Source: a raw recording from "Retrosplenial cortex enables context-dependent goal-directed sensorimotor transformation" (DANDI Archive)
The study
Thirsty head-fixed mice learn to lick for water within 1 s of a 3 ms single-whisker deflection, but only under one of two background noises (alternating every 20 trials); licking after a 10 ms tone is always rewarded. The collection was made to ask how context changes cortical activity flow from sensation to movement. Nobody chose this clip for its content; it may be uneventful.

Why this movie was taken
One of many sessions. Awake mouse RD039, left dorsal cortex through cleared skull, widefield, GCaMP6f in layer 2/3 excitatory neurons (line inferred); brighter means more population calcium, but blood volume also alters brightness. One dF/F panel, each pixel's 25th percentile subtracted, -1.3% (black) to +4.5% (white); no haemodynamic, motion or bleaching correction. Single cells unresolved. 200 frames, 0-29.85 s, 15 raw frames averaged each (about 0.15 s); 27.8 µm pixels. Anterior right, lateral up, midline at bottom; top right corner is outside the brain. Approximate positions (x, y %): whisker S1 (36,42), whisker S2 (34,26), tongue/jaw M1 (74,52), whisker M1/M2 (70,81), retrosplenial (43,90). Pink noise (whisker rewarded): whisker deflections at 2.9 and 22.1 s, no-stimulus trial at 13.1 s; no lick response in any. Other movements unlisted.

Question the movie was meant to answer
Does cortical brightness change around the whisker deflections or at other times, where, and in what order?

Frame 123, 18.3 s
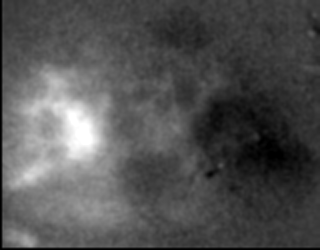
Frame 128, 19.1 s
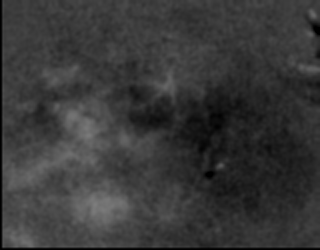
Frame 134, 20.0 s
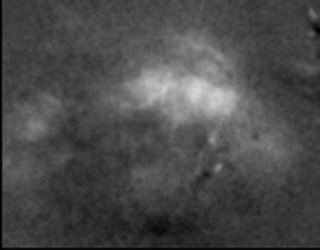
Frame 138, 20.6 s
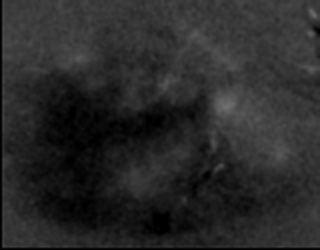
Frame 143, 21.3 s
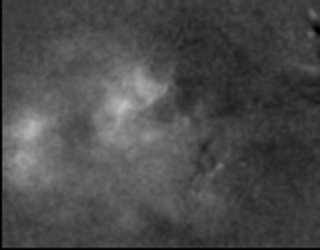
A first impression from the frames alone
Repeated motif: posterior domain and anterior somatosensory zone co-activate, then the posterior domain falls deeply while the zone re-ignites, often farther forward. Seen: both sites are active at 16.2 s. By 16.7-17.0 s the posterior domain is deeply low and activity reappears in the zone and then around tongue/jaw S1. At 26.4 s both are active again, and by 27.2 s the posterior domain is dark while a compact focus is at its brightest near the zone's front. A weaker version runs from 7.2 s (modest posterior activity, zone on) to 7.4-7.7 s (posterior deeply low). The two clear cases share a lag of about 0.8 s. Inference: this may be a stereotyped network transition in which posterior cortex is withdrawn as facial cortex is engaged. That is more specific than a general front-back opposition, which is essentially absent on average across the clip. All three follow a trial time by about 4-5 s, including the no-stimulus trial, so an unlisted event late in the trial is possible. Three cases cannot establish that.

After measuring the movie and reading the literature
Two look-alike cortical episodes, not a proven motif
In 30 s of one mouse's recording, the back of the cortex twice went dark while a spot in touch cortex brightened again, and a third time did so weakly; this was not more frequent than chance, but the clip is too short to rule a repeated pattern in or out.

In this half-minute the mouse licked to none of its three trials, yet its left cortex shows strong, patchy ongoing activity. A posterior domain, probably visual, rises and falls by a few percent, and a zone between whisker and tongue/jaw somatosensory cortex flashes. The first reader saw a sequence: both active, then the posterior falls while the zone re-ignites.

The decisive test, whole-session detection with facial video, cannot be run here, and the tests that can be run have little power. With six artificial copies inserted they detect them in 3-27% of runs.

Two of three episodes are clear. At 16.2 s both regions are bright; by 16.65 s the posterior is -0.64% and the zone 2.1%. At 26.4 s both are bright; by 27.15 s the posterior is -0.95% and a compact focus reaches 2.9%. The third is weak: the zone peaks at 7.35 s before the posterior falls, then a focus 10% of the frame farther forward persists for a frame at 1.35% as the posterior reaches -0.4%. Lags differ, the zone shifts forward in two of three, and in the second case it re-brightened before the fall.

The sequence is not more frequent than in shifted traces: 3 of 16 co-activations against 3.65 expected, or 2 of 10 falls against 2.6 under a stricter rule. Case 2 resembles case 1 no better than other moments (r=0.41 against 0.47 and 0.42). None of five other movies shows a robust excess. Against this reading, 5 of 10 falls are accompanied by zone activity above 1%, and the zone's balance moves forward after falls (p=0.017, uncorrected; same sign in GFP, p=0.10).

Could processing have made it? The display clips at -1.3%, so trough depths are lower bounds, and 150 ms averaging blurs order below one frame. Baseline subtraction cannot create the timing. There is no blood correction: the GFP movie has a similar posterior-zone correlation (0.39 against 0.33) and matches the case 2 two-region template at 0.68. The fastest falls, 1.5% in one frame against 0.69% in GFP, favour calcium (inference).

The likeliest account is coincidence of two fluctuating regions, perhaps with unlisted face movement driving the flashes; both are untested. Withdrawal of posterior cortex as facial cortex engages is neither shown nor excluded, and the claim reaches no further than this clip. The source passages read do not describe it. The nearest paper opened reports diverse spontaneous mesoscale motifs; only the particular order would be new, and it is not established.

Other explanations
1. Unlisted facial or body movement drives zone flashes (about 15%; can coexist with chance). For: the zone lies between whisker S1 and tongue/jaw S1, and case 2 is a train of flashes. Against: nothing direct; untestable without video. The corner signal shows no transient at the cases, which says little about the face.
2. A genuine stereotyped transition (about 8%). For: two clear and one weak example, forward shift p=0.017. Against: no excess over surrogates (low power); lags and focus behaviour differ between cases; at 5 of 10 falls the zone does not reach 1% while P is below zero (in 2 of those P never went below zero).
3. Haemodynamics, motion or display as the main cause (about 7%). For: no correction; GFP P has SD 0.75% and P-Z correlation 0.39, similar to the main movie's 0.33, and the GFP movie matches the case 2 P+Z template at up to 0.68, better than case 1 does (0.62). So the slow two-region pattern can arise without calcium. Against: the speed of the falls and the compact, non-vascular focus.
4. Late-trial event: onsets 3.1-4.3 s after trial, not tightly locked; three trials cannot settle it.

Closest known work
Nearest opened: PMC5328594 (passages): a rich set of spontaneous mesoscale GCaMP motifs in awake and anaesthetised mice, linked to single-neuron spikes, with longer depression epochs for thalamic neurons. Same: diverse regional ongoing activity with rises and falls. Left as new: only this particular order, which is not established here.
PMC11136495 (opened, passages): ensembles across cortex tied to spontaneous movement and arousal; two-photon, no such sequence in the passages.
PMC8285666 (opened, passages): activation and deactivation after a whisker stimulus; the deactivated area is orofacial, and it is stimulus-locked.
PMC9722264 (opened, passages): recurring slow waves, a comparable activity being noted in awake rest.
PMC6510533 (search abstract only): largely bilateral ongoing widefield fluctuations in task mice.

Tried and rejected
Loose sequence detector at three thresholds with circular-shift and joint-phase nulls: no excess in the main movie. Template matching: with the P+Z mask, 12.45 (0.65) and 18.15 s (0.64) match case 2 as well as case 1 (0.62). Fall-triggered zone brightness: main p=0.21; lower than chance in RD039_558 (p<0.01), RD052_760 (p=0.022) and also GFP (p=0.044), so that opposite tendency is not evidence about neurons. First power simulation used regular insertions and failed as a positive control; redone at random, still low. My first draft called case 3 a failure and counted most falls as dim; a check corrected both. Searches gave no specific match; the search covers open papers only.

